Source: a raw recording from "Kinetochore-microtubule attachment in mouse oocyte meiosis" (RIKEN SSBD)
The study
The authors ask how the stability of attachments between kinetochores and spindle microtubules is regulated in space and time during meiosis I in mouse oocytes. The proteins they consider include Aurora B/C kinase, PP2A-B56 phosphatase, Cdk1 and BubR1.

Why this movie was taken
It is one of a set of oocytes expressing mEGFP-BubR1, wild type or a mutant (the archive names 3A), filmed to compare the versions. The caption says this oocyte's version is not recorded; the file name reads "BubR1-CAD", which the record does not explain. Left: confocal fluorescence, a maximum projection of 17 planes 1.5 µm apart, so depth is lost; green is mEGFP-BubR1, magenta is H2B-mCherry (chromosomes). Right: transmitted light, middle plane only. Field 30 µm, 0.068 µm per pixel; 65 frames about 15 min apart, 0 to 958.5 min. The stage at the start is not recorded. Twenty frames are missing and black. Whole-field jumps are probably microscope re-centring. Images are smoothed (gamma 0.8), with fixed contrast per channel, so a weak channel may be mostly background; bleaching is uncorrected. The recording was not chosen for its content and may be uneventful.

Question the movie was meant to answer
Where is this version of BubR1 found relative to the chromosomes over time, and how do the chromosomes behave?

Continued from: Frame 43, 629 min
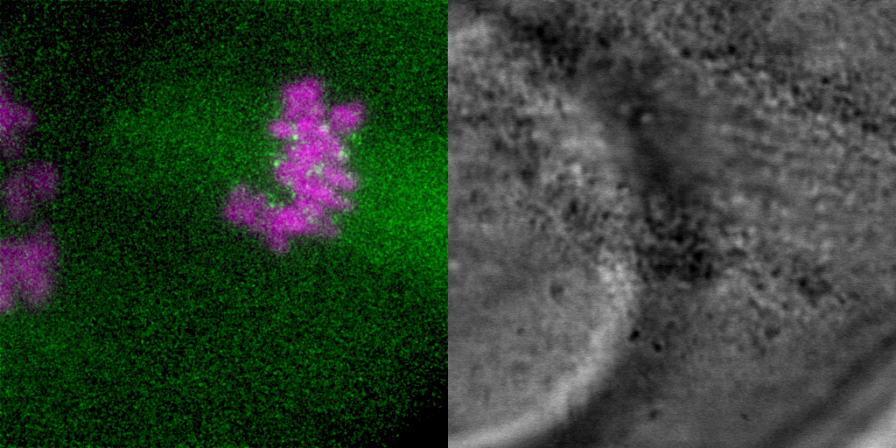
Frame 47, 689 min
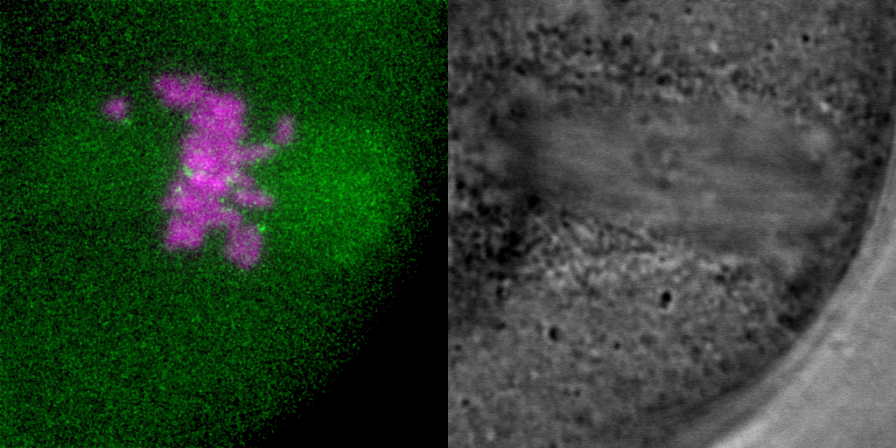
The oocyte now has a clearly recognisable meiosis II spindle but has not settled its chromosomes on it. In transmitted light, a granule-free, faintly fibrous barrel, about 22 by 10 µm at 689 min, runs from near the cleft toward the opposite cortex, with the plate near its middle. The mEGFP-BubR1 haze overlaps this barrel, more strongly on the cortical side, which strengthens its assignment as spindle-associated, although exclusion of organelles could contribute.

Congression remains unstable. At 674 min the chromosomes formed a ragged belt about 12 µm long and up to 9 µm thick; 15 min later most still formed a plate, but one lay separate on the cleft side and several projected toward the cortical pole. BubR1 puncta near some of these outliers fit immature or lost attachments. The two smallest bodies might be single chromatids, but this projection cannot show that. Mixed displacement without two separating sets argues against anaphase II. The polar-body chromatin is out of view.

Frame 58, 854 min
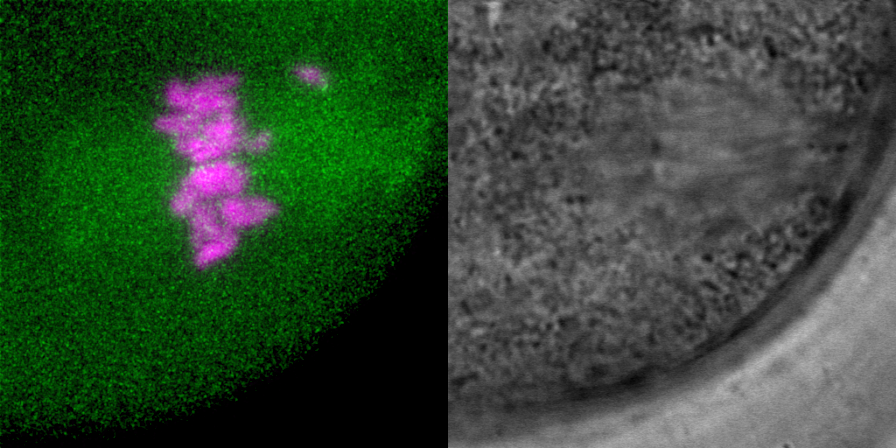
The oocyte is holding a bipolar meiosis II spindle and has gathered most chromosomes into a plate, but individual chromosomes keep leaving it. At 704 min one lay about 10 µm from the plate toward the cortical pole, with mEGFP-BubR1 at its plate-facing end, and was no longer separate 15 min later. The set widened to about 10 µm along the axis at 719 min, perhaps partly by tilting, then narrowed; by 854 min most of it forms a band about 13 by 5-6 µm.

A chromosome lay about 8 µm toward the cleft-side pole at 779 min but was no longer separate by 794 min, when another body appeared on the cortical side. A body lies in a similar place at 854 min, about 7 µm from the plate's midline, with a BubR1 punctum; the frames between are missing, so it may be the same chromosome or a new stray. Such bodies may be attached to one pole only, or be single chromatids. BubR1 puncta on the plate look sparse, fitting greater retention where attachment is poor, though bleaching could contribute.

The BubR1 haze now flanks the plate more evenly, and spindle fibres remain visible near the cortex. With no separating sets, the oocyte is probably in metaphase II arrest, which cytostatic factor normally maintains until fertilisation.

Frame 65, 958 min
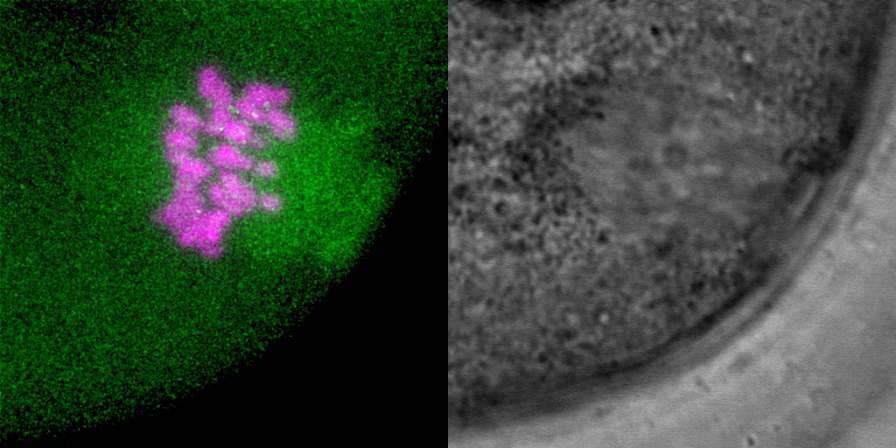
The oocyte is still in a metaphase II-like state, but its plate has loosened or turned toward the viewer. At 869 min most chromosomes formed a band about 4-5 µm thick; from 884 to 929 min it opened into separate bodies, and it now spans about 13 by 9 µm. Meanwhile, the spindle's fibrous barrel became a rounder smooth zone. Both mEGFP-BubR1 lobes persisted to 929 min; by 958 min the inner one has weakened while the cortical one remains strong. Spindle tilt explains much of this, although attachment remodelling could also scatter chromosomes.

Individual chromosomes still stray, mostly toward the cortex. The distant outlier of 854 min was gone by 869 min, when a small body lay just off the plate on the same side, so a stray may have been returning. Separate bodies lay about 7 µm out again at 913 and 929 min, and by 958 min none is apart, so strays rejoin the group or pass out of view. Two small bodies at its edge might be single chromatids.

BubR1 puncta remain sparse and faint, and two separating sets never form, so anaphase II has not begun. Overall, this version loads in prometaphase, leaves around anaphase I, and returns for meiosis II.

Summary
In oocyte meiosis, microtubules without centrosomes form a spindle, and kinetochores remake attachments until homologues can separate. This oocyte left prophase arrest between 30 and 60 min; until then the nuclear envelope kept mEGFP-BubR1 out, and by 75 min it was clearly on probable kinetochores. The bivalents spread until about 135 min, many with kinetochores facing a central, BubR1-hazy space, probably a microtubule ball. By 240-255 min, about 3 h after envelope breakdown, most were stretched along one axis with BubR1 at opposite ends, implying opposing pulls on a bipolar spindle; bipolar spindles take 3.4 ± 1.3 h in other mouse oocytes [PMC7253481]. They formed a loose belt by 270-300 min and were reshuffled within it by 344 min, never tightening into a plate. BubR1 puncta faded by 404 min and were gone at 419 min, when homologues were separating, as expected if checkpoint silencing released APC/C and separase. At 434 min the outer set had reached the cell edge, and by 509 min an apparent polar body was present and BubR1 had returned to the retained chromosomes. These dispersed, gathered into an irregular plate by 629 min, and remained in a metaphase II-like state with stray chromosomes until 958 min. Microtubules were unlabelled, so spindle forces are inferred.

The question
The movie answers partly. This version is excluded from the nucleus at 0-30 min. It marks probable kinetochores, at bivalent tips and inward edges, from 75 min (see 135 and 255 min), and stays there during stretching. It fades from 344 to 404 min, shows no puncta at 419-434 min, returns by 509 min, peaks near 524 min and becomes sparse by 958 min. A haze also occupies the probable spindle. The chromosomes biorient in appearance, align poorly, segregate, and never hold a tight meiosis II plate. Without a kinetochore marker, kinetochore identity and segregation errors are unproven. With the version unrecorded here and in the three sibling recordings, none of this can be attributed to wild-type or mutant BubR1.

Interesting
1. The oocyte entered anaphase I without a tight plate (344-419 min). BubR1 loss may mean that attachments satisfied the checkpoint despite poor alignment, or that silencing was premature. Mouse meiosis I is known to proceed despite misaligned bivalents [PMC3898714], and one sibling (L6) also divided from a staggered set, so this need not reflect a mutant. In another (L15), puncta faded gradually without any division by 958 min, so slow dimming alone does not show silencing; the complete loss and return seen here is stronger evidence. I am fairly sure of the sequence, but tilt and the 15-min interval limit it. Faster 3D imaging with Mad2, securin and kinetochore markers would test this.

2. Retained chromosomes scattered at 539 min and later kept straying, to about 10 µm from the plate at 704 min and about 7 µm at 913 and 929 min, with two small bodies beside the group at 958 min. Unstable attachment or early loss of sister cohesion could explain this. Straying is fairly certain; single chromatids are only a guess. Cold-stable microtubule staining and chromosome spreads with kinetochore counts would separate these.

3. BubR1 haze flanks the chromosomes and becomes uneven, strongest toward the cortex through most of meiosis II. It could reflect spindle binding, or soluble protein where organelles are excluded; tilt could cause the asymmetry. I am moderately sure of spindle enrichment. Tubulin co-imaging, an mEGFP-only control and nocodazole would test it.

